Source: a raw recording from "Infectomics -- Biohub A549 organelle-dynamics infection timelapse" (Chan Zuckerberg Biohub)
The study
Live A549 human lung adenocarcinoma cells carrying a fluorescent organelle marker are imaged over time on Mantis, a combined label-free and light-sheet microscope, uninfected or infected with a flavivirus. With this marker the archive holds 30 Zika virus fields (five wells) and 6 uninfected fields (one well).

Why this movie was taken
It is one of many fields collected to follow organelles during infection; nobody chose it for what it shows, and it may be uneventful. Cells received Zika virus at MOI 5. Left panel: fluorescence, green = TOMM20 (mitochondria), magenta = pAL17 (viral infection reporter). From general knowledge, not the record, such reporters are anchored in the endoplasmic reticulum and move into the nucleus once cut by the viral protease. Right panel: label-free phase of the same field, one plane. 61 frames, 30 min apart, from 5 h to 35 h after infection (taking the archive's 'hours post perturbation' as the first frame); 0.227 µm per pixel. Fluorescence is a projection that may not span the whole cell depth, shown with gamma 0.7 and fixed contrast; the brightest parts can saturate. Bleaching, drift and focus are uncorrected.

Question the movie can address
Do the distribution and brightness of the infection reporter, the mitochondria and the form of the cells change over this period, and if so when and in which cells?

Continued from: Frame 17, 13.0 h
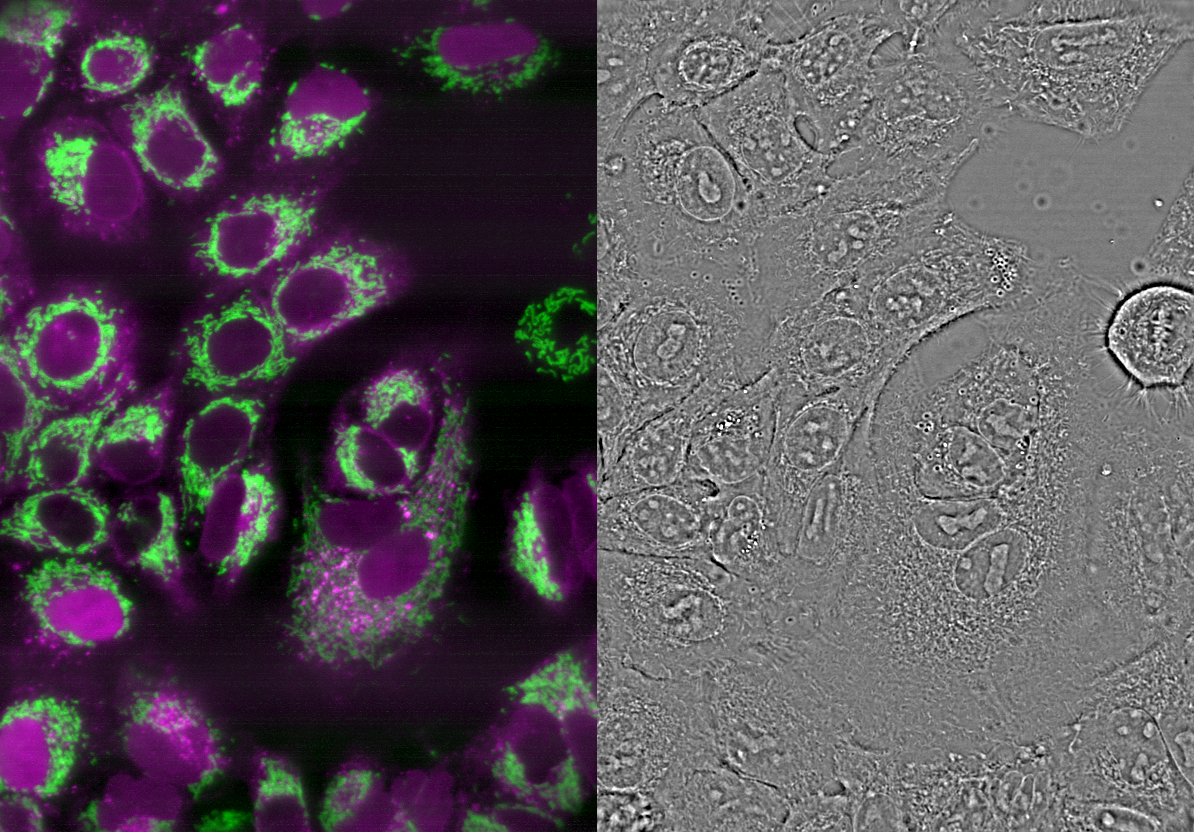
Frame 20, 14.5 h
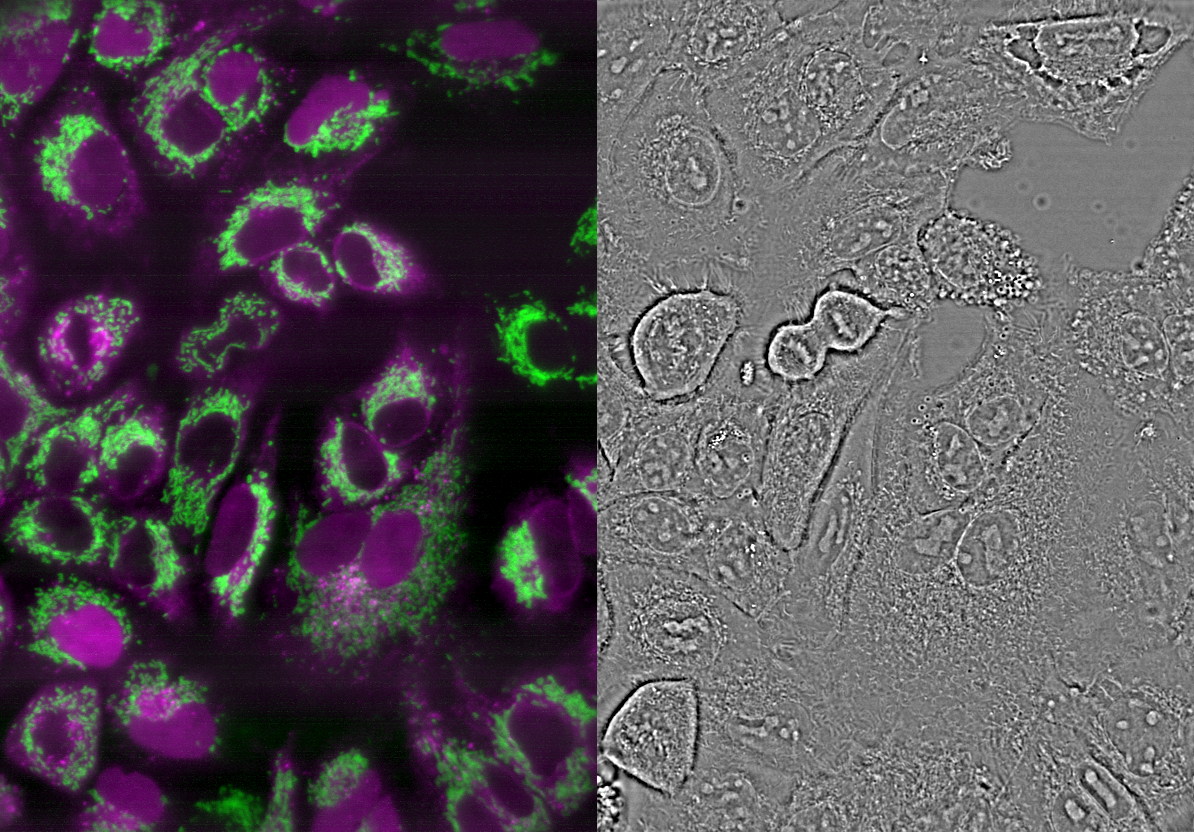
A cell that has built up strong nuclear pAL17 now enters mitosis, so a likely infected cell can still divide. The bright nucleus at the lower-left edge, which had been gaining reporter since about 10 h, loses its contrast by 14.0 h, and the cell is rounded by 14.5 h, probably because the envelope opened and reporter dispersed. Just above, the elongated cell's nucleus stays bright in interphase, with little reporter left around it, and remains the clearest case of cleavage.

Other cells divide too. The right-edge cell completed the suspected metaphase and its daughters flatten by 13.5 h; the cell above the giant one rounds at 13.5 h and splits by 14.0 h. Its lower-left neighbour is flat at 14.0 h yet in cytokinesis at 14.5 h. A far-left cell also rounds, with pAL17 clumps flanking a dark bar, probably a metaphase plate.

The nearby clumped reporter persists as a juxtanuclear patch, possibly ER or Golgi-associated. In the slender cell beside the giant one, mitochondria look thicker and more clumped while its nucleus stays dim, but narrowing of the cell could explain this. At the lower-left corner a body mostly out of view becomes beaded and refractile from 13.0 h, perhaps an early death.

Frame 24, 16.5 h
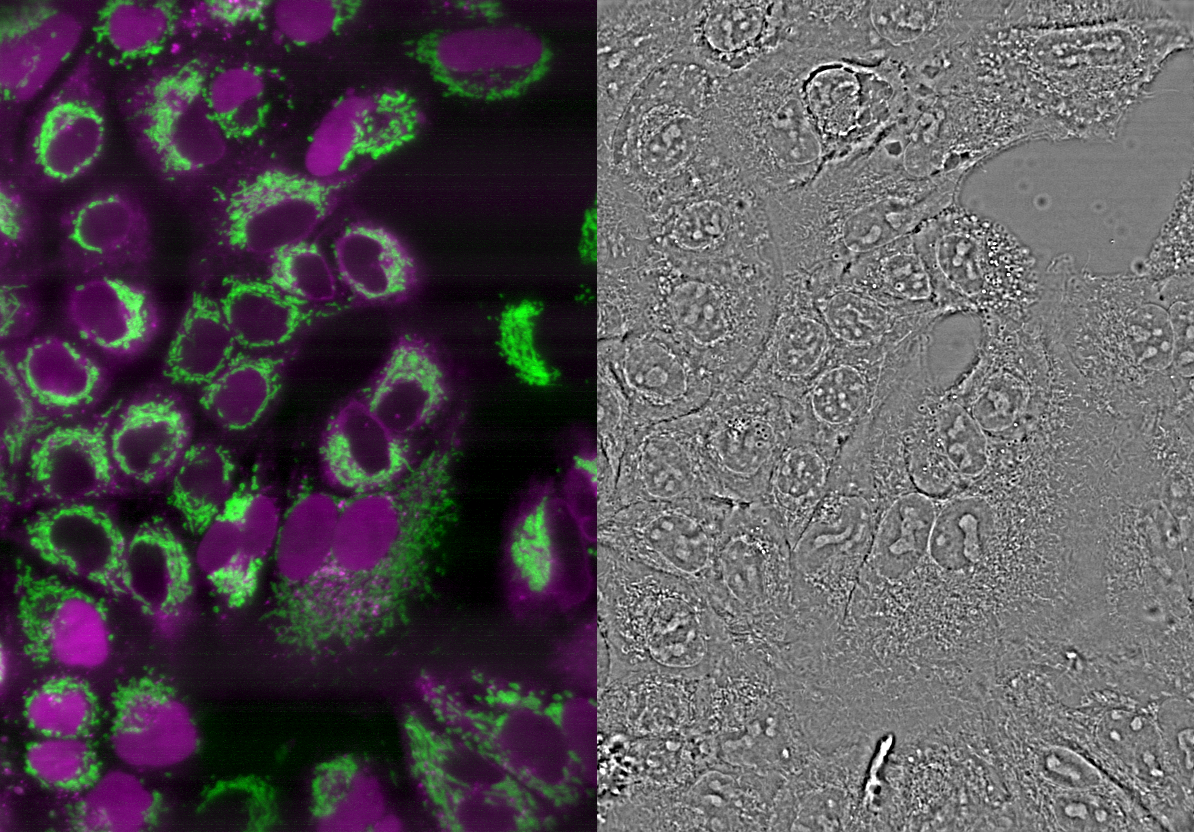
The cells still divide readily while nuclear reporter accumulation spreads to more of them and some mitochondria change. The far-left metaphase cell separates by 15.0 h. The elongated cell above the slender one goes from flat to rounded by 15.0 h and has divided by 15.5 h. The large upper-left cell rounds at 15.5 h with mitochondria gathered on one side, and by 16.0 h its lower daughter has only a thin crescent of them, so inheritance was unequal.

The lower-left daughters refill their nuclei with pAL17 to a level well above most other new daughters, as their bright mother had. Beside them, the juxtanuclear patch fades as the nucleus fills evenly. In the giant cell, puncta fade and the nucleus that had lagged now brightens too. The slender cell's nucleus, dim until 15.0 h, has risen by more than half at 16.5 h. ER-to-nucleus release by viral protease fits all of these.

The slender cell's mitochondria collapse into thick clumps although its nucleus broadens, weakening the narrowing explanation. A right-hand cell with little reporter also gathers its mitochondria into a compact crescent, so clumping is not specific to reporter-positive cells.

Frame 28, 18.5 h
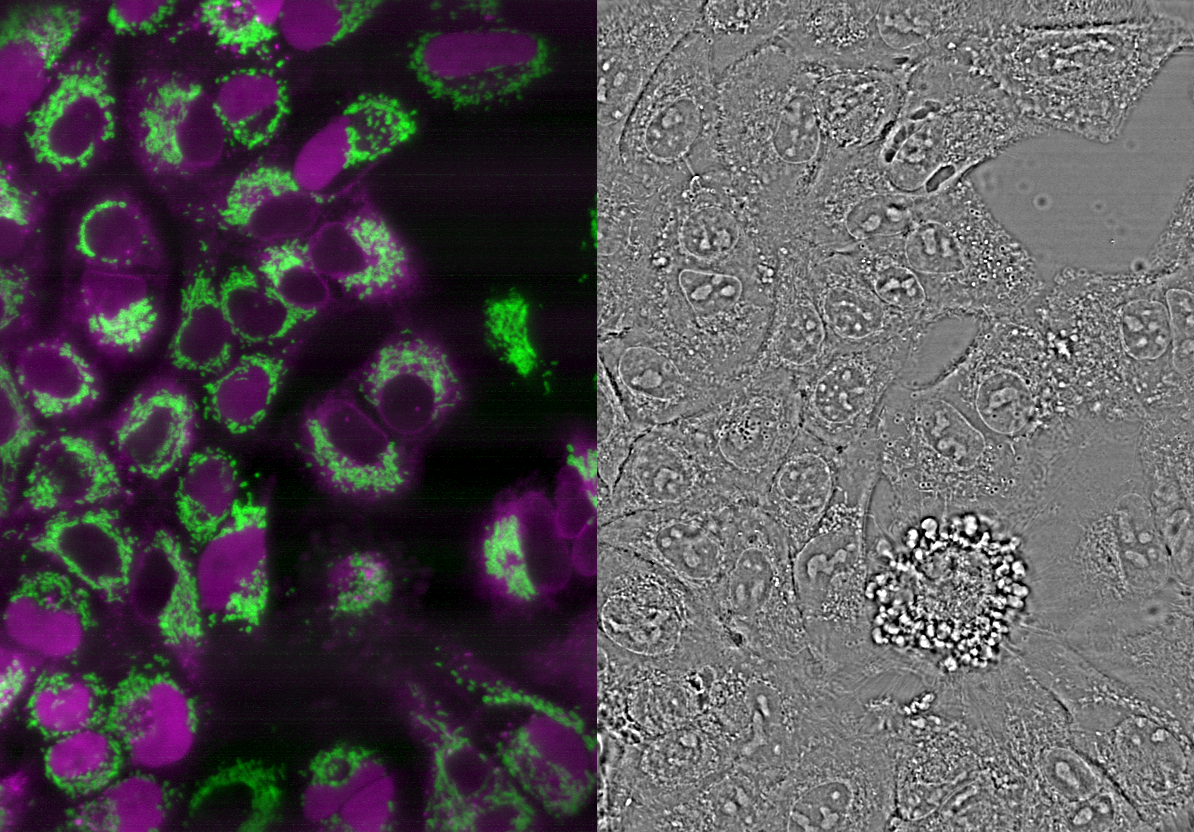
The giant binucleate cell abruptly collapses, giving the field its first strong candidate for cell death. Through 18.0 h it remains flat with two reporter-filled nuclei, although its peripheral mitochondria look increasingly short and sparse. By 18.5 h it is a refractile ball covered in blebs, with retraction fibres left behind. Such blebbing usually means actomyosin contraction is forcing membrane away from the cortex, as in apoptosis. Its nuclei no longer show as pAL17-filled ovals; a small core of TOMM20 and reporter puncta remains. Nuclear leakage would fit, but abnormal mitotic entry is not excluded, and the taller cell may scatter light or exceed the imaged depth.

Its higher nuclear pAL17 preceded collapse by about five hours, making infection-related death plausible but unproven. The two cells that overlay it remain flat and intact with dim nuclei, arguing against general toxicity. The slender cell and the lower-left daughters keep bright nuclei without dying, so this signal does not predict immediate death. The elongated lower-left cell, the first to fill its nucleus, has dimmed by about a quarter since 17.5 h while staying flat.

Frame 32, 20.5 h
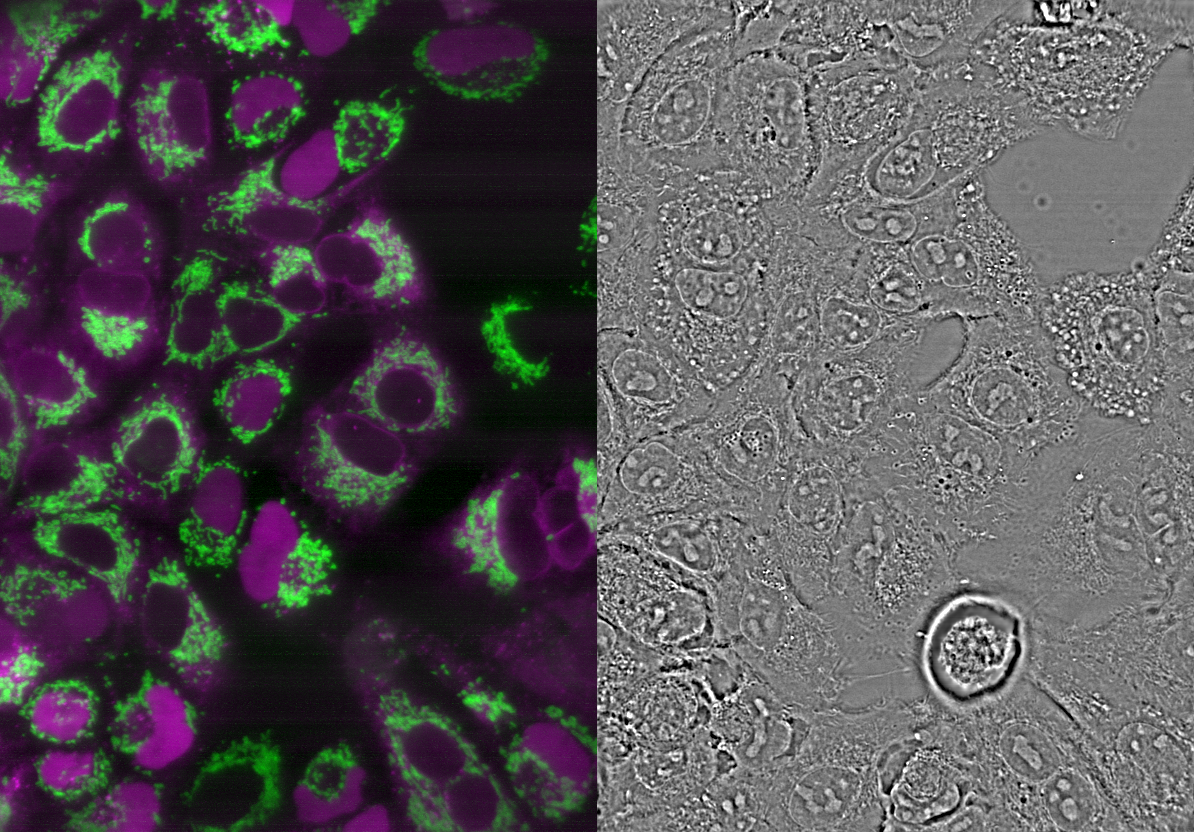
The giant cell is now almost certainly dead, so abnormal mitosis no longer looks likely. Through 19.5 h it shrinks while its blebs merge into fewer, larger ones holding diffuse pAL17, and its mitochondria break into sparse fragments. By 20.0 h it is a smooth refractile ball, and by 20.5 h nearly all fluorescence is gone. An apoptotic-type collapse followed by membrane rupture and protein leakage would fit, though the ball may also have lifted out of the imaged depth. A second refractile, blebby body appears at the upper edge by 19.5 h.

The elongated lower-left cell drains its reporter-filled nucleus: nuclear pAL17 halves between 18.5 and 20.5 h while neighbouring nuclei stay bright. Its nuclear outline and nucleoli persist in phase, so this is not mitosis. A leaky nuclear envelope would fit; export or loss of reporter is possible.

In the slender cell the reporter-filled nucleus becomes bean-shaped, with clumped mitochondria in its hollow; bright nuclei near the lower edge are similarly indented. In other work, Zika gathers ER into a juxtanuclear compartment and the nucleus beside it becomes bean-shaped (PMC8699624), so infection is a stronger reading here, though replication sites are not labelled. I see no clear new division.

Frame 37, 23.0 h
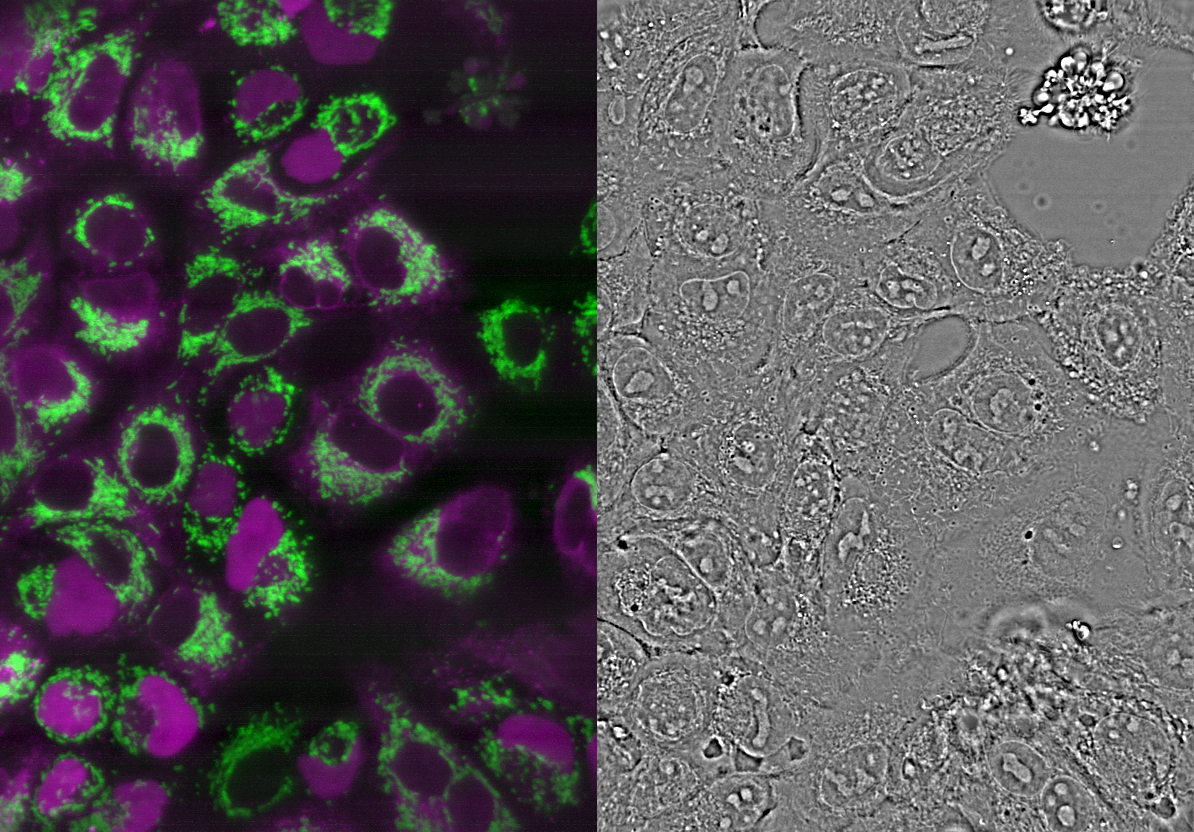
The infected culture loses another cell abruptly. The upper-right cell, still flat and granular at 21.0 h with moderate pAL17 in its nucleus, is a detached-looking cluster of blebs by 21.5 h with little fluorescence left, consistent with apoptotic collapse. The giant cell's remains become lumpy and then disperse into debris by 23.0 h, confirming its death.

Two reporter-filled nuclei empty and refill. In the slender cell, nuclear pAL17 drops by half at 21.5 h while the surrounding cytoplasm brightens, then fully recovers by 22.0 h. The elongated lower-left cell, whose nucleus had been draining since about 18 h, is barely brighter there than in its cytoplasm at 21.5 h; it then doubles its nuclear signal by 23.0 h in a now indented nucleus. Most neighbours do not dim, so each envelope may have ruptured and resealed, letting soluble reporter leak and be re-imported, quickly in one cell and slowly in the other. For the second cell this explains the late rise better than new cleavage, because the nucleus had been full before.

Central cells keep dim nuclei, a perinuclear reporter rim and threadlike mitochondria, so responses remain uneven. The right-hand reporter-poor cell re-spreads its mitochondria around the nucleus and loses many granules, so its suspected stress was at least partly reversible.

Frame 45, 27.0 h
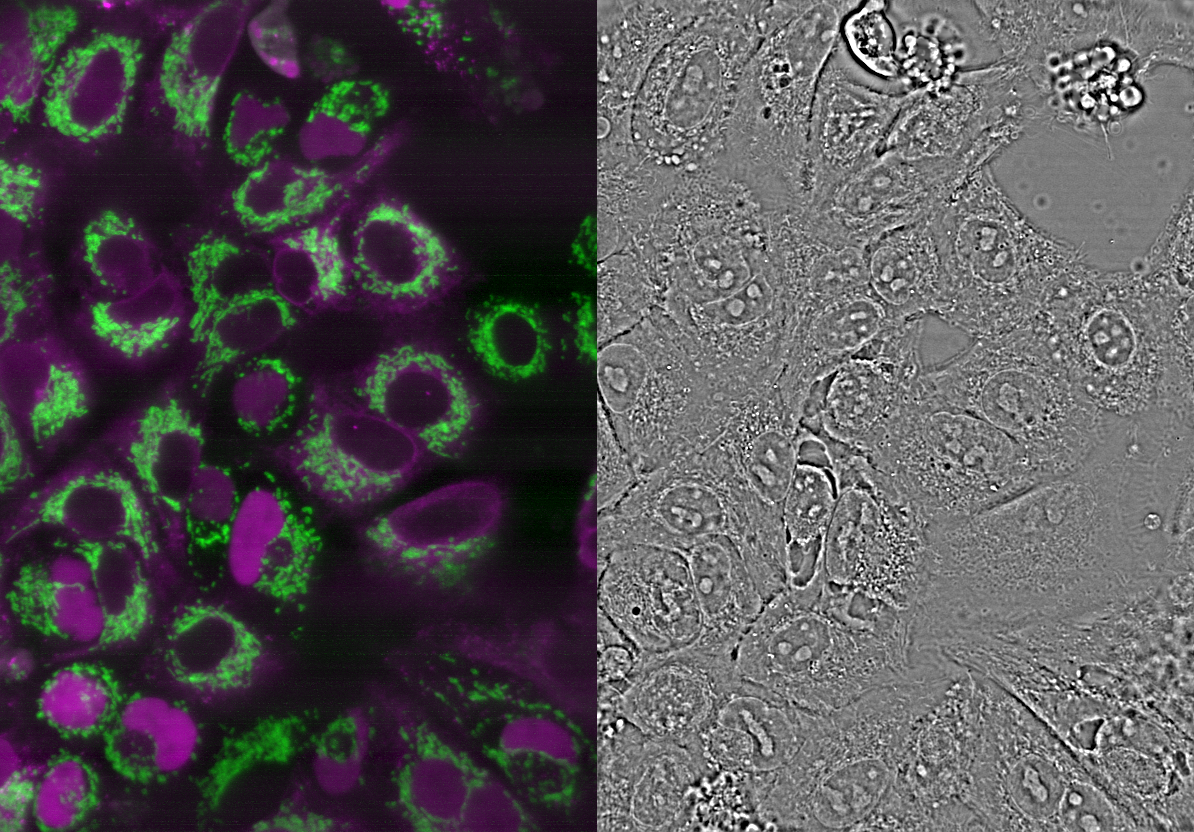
Death is now more convincingly falling on cells with strong nuclear pAL17. At the lower-left edge, a reporter-filled cell is intact at 23.0 h, but a blebbing cluster with little fluorescence occupies its place by 26.5 h. At the upper edge, a blebbing body appears by 25.5 h where a compact reporter-bright cell had been, and a second collapsed body joins it by 27.0 h. Apoptosis late in infection would fit, but the tally is small and edge cells are hard to trace.

Bright nuclei still do not mean immediate death: the slender cell keeps its kidney-shaped nucleus. In the left cluster, a reporter-filled nucleus narrows and becomes notched by 27.0 h, with mitochondria crossing the notch, probably pushed by crowded organelles or remodelled ER. The slender cell's moderately reporter-positive neighbour retracts from its contacts, with sparse, short mitochondria.

Central dim-nucleus cells keep threadlike networks, and the right-hand reporter-poor cell holds its re-spread mitochondrial ring, supporting recovery. I see no clear division.

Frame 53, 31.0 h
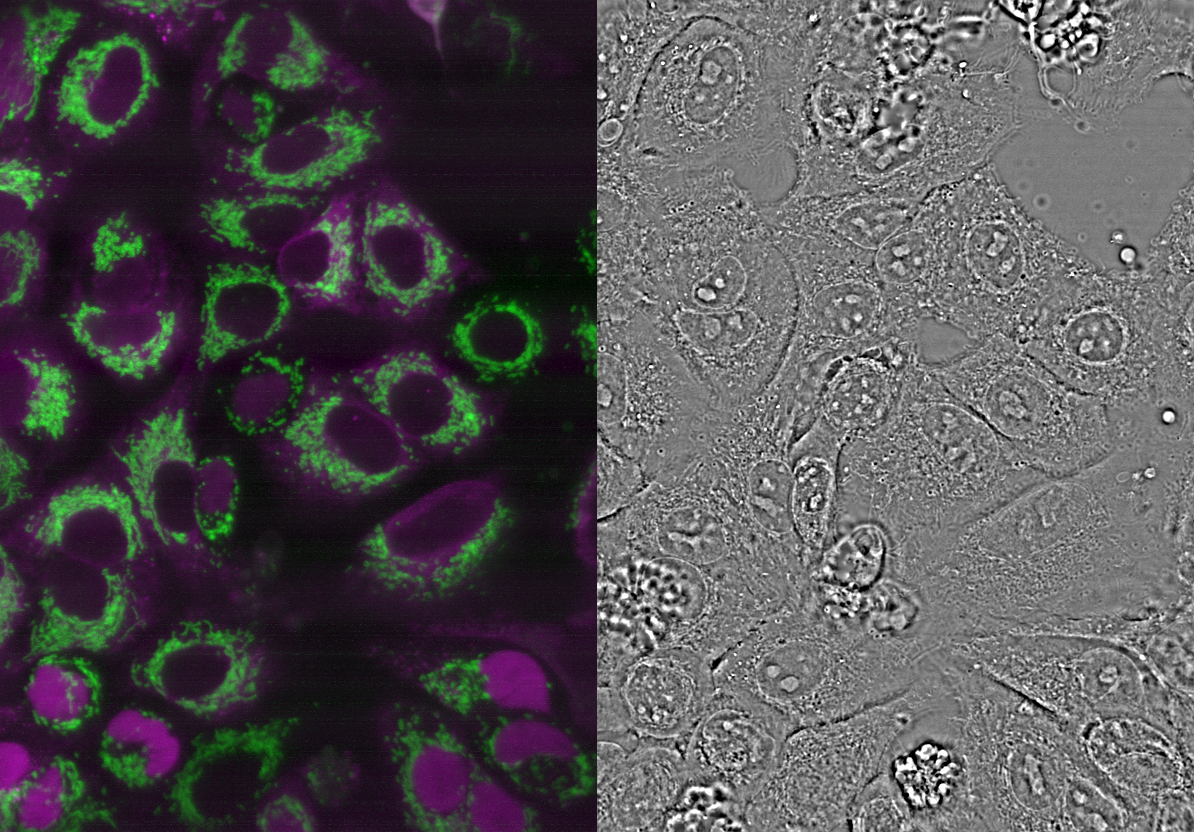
The cells with the strongest nuclear pAL17 are now being lost in quick succession, strengthening the link between reporter accumulation and death. In the left cluster, the notched nucleus, in the cell that had emptied and refilled it, is intact at 28.0 h. By 28.5 h its reporter has spread into pale lobes around clumped mitochondria, and by 29.0 h nearly all fluorescence is gone, leaving granular remains over living neighbours.

The slender cell follows more slowly. Its mitochondria tighten in the nuclear hollow and its margins pull in through 29.5 h; by 30.5 h it is a shrunken ball, and by 31.0 h blebbed, almost non-fluorescent remains. It survived about 15 h after its reporter rise, so death is probably a delayed outcome of infection. Apoptotic collapse followed by membrane leakage would fit, but no caspase marker confirms it.

At lower right a strongly reporter-filled nucleus appears within one frame at 30.0 h, where a ring of mitochondria lay in faint reporter. Resealing and re-import would fit, but a nucleus entering the imaged depth is possible.

The upper reporter-bright cell and a moderately positive lower cell also collapse. Two indented, bright nuclei at lower left persist, while dim-nucleus neighbours keep extended networks, perhaps less infected or uninfected.

